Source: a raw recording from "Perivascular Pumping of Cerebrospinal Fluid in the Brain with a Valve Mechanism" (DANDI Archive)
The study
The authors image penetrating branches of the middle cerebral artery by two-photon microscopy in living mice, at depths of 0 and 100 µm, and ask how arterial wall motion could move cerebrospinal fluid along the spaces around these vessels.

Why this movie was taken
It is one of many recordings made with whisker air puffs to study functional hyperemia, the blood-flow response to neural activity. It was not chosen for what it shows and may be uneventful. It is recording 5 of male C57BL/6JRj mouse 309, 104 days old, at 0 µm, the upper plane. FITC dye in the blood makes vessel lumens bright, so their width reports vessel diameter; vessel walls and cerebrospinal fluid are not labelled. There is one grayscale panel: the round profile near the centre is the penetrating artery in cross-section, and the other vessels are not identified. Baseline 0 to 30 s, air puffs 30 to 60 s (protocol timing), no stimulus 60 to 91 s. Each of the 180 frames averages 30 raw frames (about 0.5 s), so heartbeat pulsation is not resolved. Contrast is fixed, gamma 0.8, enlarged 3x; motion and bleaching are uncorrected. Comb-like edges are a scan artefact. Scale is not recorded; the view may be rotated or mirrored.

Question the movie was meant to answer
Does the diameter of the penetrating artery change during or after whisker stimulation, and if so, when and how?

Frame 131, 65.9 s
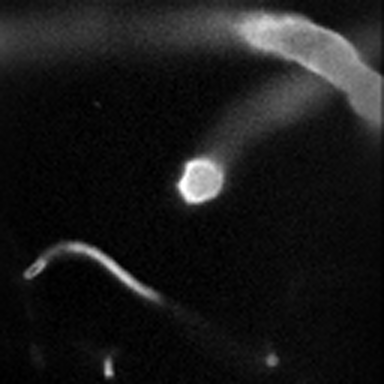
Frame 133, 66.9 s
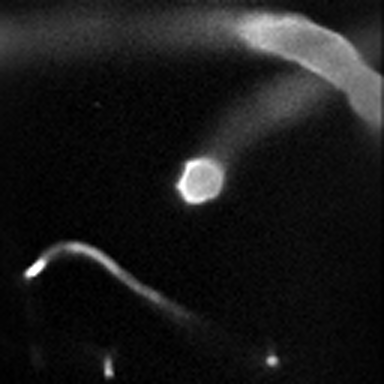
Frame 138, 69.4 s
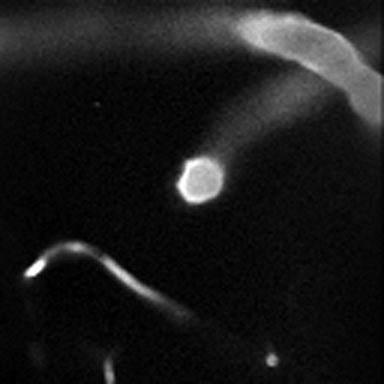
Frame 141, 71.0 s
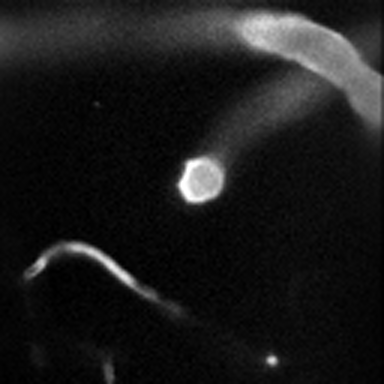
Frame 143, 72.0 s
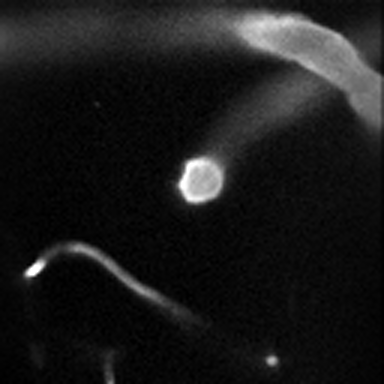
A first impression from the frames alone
Blood cells in the slowed capillary may move in stops and starts. Seen: at 65.9, 71.0 and 72.5 s a dark core with an intact plasma rim fits inside the short bright end, and at 72.5 s small dark spots are separately visible past the crest. Yet the notes estimate an advance of about three vessel widths per half second. Inference: a cell moving steadily at that speed would be smeared over several widths in a half-second average, so a sharp core needs it to sit nearly still for much of that time. Either cells pause and then jump, or the gaps linked between frames are not the same cells and the speed and direction are wrong. Intermittent motion would suggest a cell repeatedly catching and releasing, perhaps a white cell leading a queue.

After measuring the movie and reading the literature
Uneven blood cell speed in one slowed capillary
In one mouse brain capillary that suddenly slowed, blood cells seem to have moved unevenly, nearly standing still in a few half-second frames, which looks like a mild version of the short capillary stalls already known; the cause was not tested.

The decisive test, following cells through the 30 raw frames behind each average, could not be run here, and my test of whether the whole file of cells pauses together failed. What follows is limited to one event in one capillary.

Single cells become visible because flow in this capillary changed suddenly. For most of the first 129 frames the lumen is evenly gray, as expected when many cells pass in each half-second average. At frame 130-131 (about 65.5 s) it breaks into dark units separated by bright plasma, travelling from the deep tail on the right to the bright end on the left. The reader's dark cores are present in 3 of 3 named frames, and the two separate spots at frame 144 are real.

The reader argued that a sharp core cannot come from steady motion. At the bright end this is weak: that segment is only about 20 px long, clipped, and appears to dive. In the open stretch, the edge of a passing cell cannot be steeper than the inverse of its local advance per frame. Against steady motion at the tracked unit's own mean of 24 px per frame, 3 of 41 frames (136, 139, 144) exceed the 99% limit, with 0.4 expected, and on the strictest count only frame 136 lies beyond all simulations. Of the reader's frames, 144 passes, 141 is borderline and 131 does not. One unit is compact, stretched, then compact again over frames 136-139 with nearly constant darkness, which suggests the same cells changing speed.

Averaging could create sharp cores only if few raw frames contributed. Noise is normal and no frames are duplicated, so this is unlikely but not excluded. Heartbeat at 5-10 Hz is too fast to explain the edges. A deep 1-2 Hz modulation, such as breathing, would explain all of them. That would be uneven motion without any sticking.

The cause is untested. Sharp frames occur at different positions, which speaks against one sticking point in view. In two of the three sharpest frames more than one unit is compact, so a hesitation of the whole file is plausible. A white cell leading a queue cannot be judged without a label. The slowing coincides with the start of one arterial dilation of three.

Among 5 other movies, one capillary in another mouse (rec_16006620) holds a cell at a bend for 3-4 frames on three occasions. The same capillary in rec_16006568 flows smoothly.

Brief capillary stalls in mouse cortex are published (PMC10495839; PMC12340613). This looks like a partial, stuttering one. The source record mentions no capillary flow; the paper itself was unavailable.

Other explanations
1. Steady motion, sharpness by chance (about 15%). For: with permissive settings only frame 136 lies outside all simulations at 24 px per frame, and two of the reader's three frames do not pass. Against: 3 of 41 above the 99% limit when 0.4 is expected; compact-stretched-compact sequence of one unit.
2. Slow rhythmic modulation such as breathing (about 25%). For: 90% modulation at 1-2 Hz reproduces every slope, and 3 Hz nearly does (maximum 0.089). Breathing was not recorded. Against: such deep modulation would be unusual in a capillary (background knowledge). This would still be uneven motion, but not sticking. Heartbeat-like 5-10 Hz gives at most 0.057, too little.
3. Uneven averaging or dropped and repeated raw frames (about 3%). Against: normal noise, no duplicates. Not fully excluded without raw frames.
4. Different cells linked between frames (about 10% per link). Against: roughly conserved darkness in 136-139, monotonic positions. Direction support is weak in 132-141 (R2 0.60 forward, 0.58 reverse) and better in 157-165 (0.87 vs 0.45).
5. A cell catching repeatedly in view, or a white cell leading a queue (about 15%). No label and no identifiable leading body; sharp positions differ in this vessel, although holds at one bend do occur in rec_16006620.
6. Arterial dilation as trigger. Coincides in 1 of 3 dilations (frame 130); two larger ones, near frames 5 and 67, had no such slowing.

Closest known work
Nearest opened: PMC10495839 (passages read), Bessel two-photon imaging of capillary stalls in mouse cortex; most stalls last under 8 s and slower methods miss them. Same: brief interruptions in single capillaries, unlabelled cells. Different: cells unmoved between frames count as stalled and small shifts count as flow. Left as new: only a frame-by-frame shape and position record of one unit during a partial slow-down.
PMC12340613 (passages read): brief stalls with flux and oxygen; notes that a capillary may flow and re-stall between time points. Different: no cell positions.
PMC6750893 (abstract only): red cells and flow at bifurcations; a possible mechanism only.
Kleinfeld 1998 (cited; PMC28114 not available): from memory reports irregular capillary flow and stalls; a lead that would further reduce novelty.

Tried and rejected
Rigid-column fit, constant vs variable speed: R2 0.61 to 0.93 for frames 131-141, but independent fits to the two vessel halves were degenerate and disagreed, so fitted speeds are not evidence. Edge sharpness in the two halves was uncorrelated (rho 0.01). My first benchmark of 35 px per frame was too fast for the unit followed; at 24 px the frames beyond all simulations fell from as many as 7 to 1-3 depending on settings. An earlier claim of at least threefold speed variation is dropped. Duplicates, drift and noise changes checked and rejected. Brightness blocks in rec_16006615 not counted.

